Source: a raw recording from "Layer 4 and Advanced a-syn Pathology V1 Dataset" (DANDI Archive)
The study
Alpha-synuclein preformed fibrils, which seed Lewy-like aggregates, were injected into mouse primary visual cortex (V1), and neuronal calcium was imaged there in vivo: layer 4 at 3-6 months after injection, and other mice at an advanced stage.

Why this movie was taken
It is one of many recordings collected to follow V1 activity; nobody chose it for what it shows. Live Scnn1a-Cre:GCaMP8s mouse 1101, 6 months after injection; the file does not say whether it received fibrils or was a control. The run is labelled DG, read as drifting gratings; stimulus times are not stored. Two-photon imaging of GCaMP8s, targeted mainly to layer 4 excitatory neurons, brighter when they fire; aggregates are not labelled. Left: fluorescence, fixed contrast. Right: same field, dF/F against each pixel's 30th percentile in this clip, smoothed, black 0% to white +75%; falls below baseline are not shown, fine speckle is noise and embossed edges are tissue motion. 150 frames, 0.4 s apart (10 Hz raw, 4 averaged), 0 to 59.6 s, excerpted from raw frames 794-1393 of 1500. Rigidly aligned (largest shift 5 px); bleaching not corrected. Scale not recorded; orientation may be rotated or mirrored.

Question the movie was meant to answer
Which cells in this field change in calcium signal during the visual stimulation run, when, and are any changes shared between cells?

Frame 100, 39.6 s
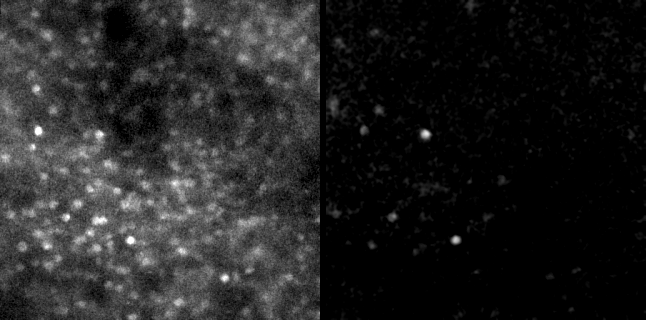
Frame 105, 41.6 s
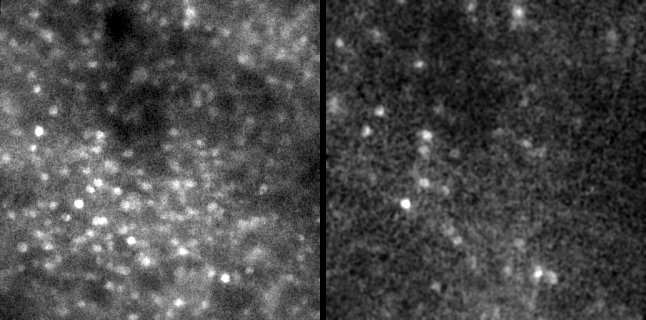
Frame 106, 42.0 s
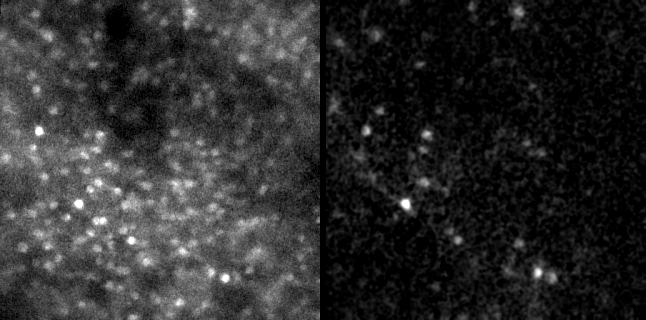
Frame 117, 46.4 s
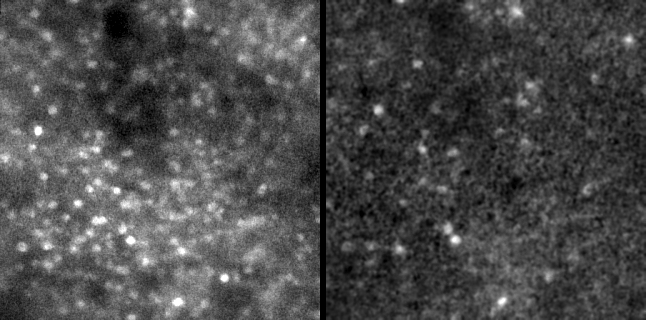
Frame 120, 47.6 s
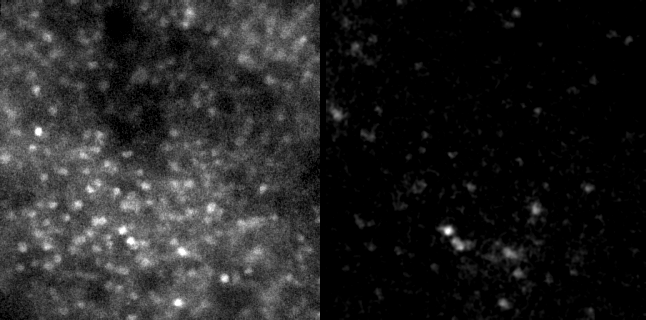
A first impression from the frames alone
Two touching layer 4 neurons trade dominance several times, not once. The notes describe one exchange at 44.8-47.6 s, but comparing positions across sheets suggests more. The plateau cell leads at 38.8, 44.0 and 45.6 s; the neighbour leads at 47.6, 49.2, 50.4 and 50.8 s; the plateau cell leads again at 52.4 s with the neighbour faint; the neighbour site is active at 56.4 s; the plateau site is active at 59.6 s. Alternation over seconds fits opposite tuning under changing gratings, adaptation or local competition through inhibition. Opposite changes in touching cells cannot come from shared neuropil, although a small sideways or focal shift could favour one soma.

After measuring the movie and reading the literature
Neighbouring neurons swap lead but show no alternation
Two nearby brain cells do swap which one looks relatively more active four times in 21 seconds, but their signals overlap and are not clearly opposed, and about one in seven far-apart pairs of active cells swap at least as often.

Two tests this claim needs could not be run: sorting by grating direction (no stimulus times) and tracing the pair through all 1500 raw frames. The cause is therefore untested; what follows concerns one pair in one 60 s excerpt.

The swaps are seen. The plateau cell and its neighbour are distinct somata 12.8 px apart. From 38.8 s the larger relative rise passes to the neighbour at 46.8 s, back at 52.0 s, to the neighbour at 54.0 s, and to the plateau cell in the final frame alone. A different baseline, or the soma edge where clipping is small, leaves all four within one frame.

Alternation is not supported. While the neighbour leads, the plateau cell remains about 58% above its own low baseline, and the neighbour is brighter in absolute terms in 4 of 53 frames, with the caveat of clipping. Both are active in 32% of late frames against 28% expected. Late correlation is -0.09 and whole-clip +0.41; demixing agrees. The plateau cell is more opposed to far-away cells (median -0.37 over 44) than to this neighbour, and 136 of 1006 distant active pairs reverse as often or more.

Several results go against me. Four reversals is above the average of about two. Among just 7 active close pairs the median correlation is -0.09 against +0.09 for distant ones, and the plateau cell falls in 4 of 5 large neighbour rises, though by a mean of only 4 units (P=0.14). One of the six movies has slightly more opposed close pairs than distant ones over the whole clip. My circular-shift correlation test flagged 15 of 44 unmodified traces, so its P values carry little weight. Mild competition is not excluded.

Could processing or motion produce it? Averaging four raw frames cannot create swaps lasting seconds, but relative dF/F and clipping shape which cell seems dominant; the excerpt cuts off after the last swap's first frame. Rigid shifts are too small. Focus is less settled: a static-tissue match index correlates 0.50 with the difference between the cells (shift null P=0.09; 5% of distant pairs are as strong), and removing it leaves the difference near zero with 11 crossings.

Nearby V1 cells with differing preferences are well known, and ensemble stimulation can suppress nearby differently tuned cells. Different tuning is thus the ordinary inference. Treatment is unrecorded, so nothing is attributable to fibrils, and no source paper was found.

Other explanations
(1) Opposite tuning under changing gratings. For: mixed preferences among V1 neighbours. Against strictly 'opposite': co-activity is not below chance. Merely different tuning fits the best explanation. The test needed, sorting by direction, cannot be run. (2) Local competition or adaptation, about 0.06. For: the demixed P falls from 240 to 209 as A rises at 46.0-46.8 s; P changes in the negative direction in 4 of 5 large A rises (-15, +12, -3, -12, -2). Against: the mean is only -4.0 and random times give one as low in 14% (P=0.14); partial correlation after removing the tissue-match index is +0.04. (3) Focal or lateral shift, about 0.12. Residual shifts are at most 0.5 px and soma centroids move at most about 0.6 px, so lateral shift cannot carry signal across 12.8 px. A sharpness correlation of -0.72 came from active cells and is 0.0 and 0.11 in static tissue. But a static-tissue match index still correlates 0.50 with the P-A difference; A correlates -0.50 with it, beyond the 5th percentile of 46 active cells (-0.48); the shift null gives P=0.09, and 54 of 1006 distant pairs (5%) are as strong. A focal contribution is therefore not excluded. (4) Clipping and baseline choice as sole cause, about 0.02: the reversals survive two baselines and the soma-edge measure.

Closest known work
Nearest: PMC5078743 (passages opened): horizontal salt-and-pepper mixing of orientation preference in mouse V1, with layer 4 included. Same: adjacent cells that respond differently. Differs: known stimuli, anaesthetised, no fibrils. PMC4974656 (passages opened): tuning similarity falls with distance (length constant about 40 um), with substantial local diversity. Differs: flashed gratings, population tuning. PMC10774145 (passages opened): compact cotuned photostimulated ensembles activate nearby iso-oriented cells and suppress nearby cells preferring other orientations. Closest mechanism for competition; differs by causal ensemble stimulation. PMC8643497 (passages opened): striatal fibril seeding; S1 pairwise correlations rise during whisking and are unchanged when stationary. Differs: area, injection site, no adjacent-pair alternation in the passages read. Nothing is left as new beyond this one pair's timing.

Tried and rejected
Sharpness correlation of -0.72 rejected as focus evidence after masking active cells, but the static-tissue match index was kept as a live concern. Left-panel brightness not used alone because P's core clips. Synthetic controls: strong anti-phase detected, 0.4 admixture not (P=0.15); with real unrelated traces the test flagged 15 of 44 even with nothing added and 35 of 44 at admixture 1, so the test was set aside as uncalibrated. Finding the same pair in same-mouse movies failed at registration. Not runnable: all 1500 raw frames, sorting by grating direction.

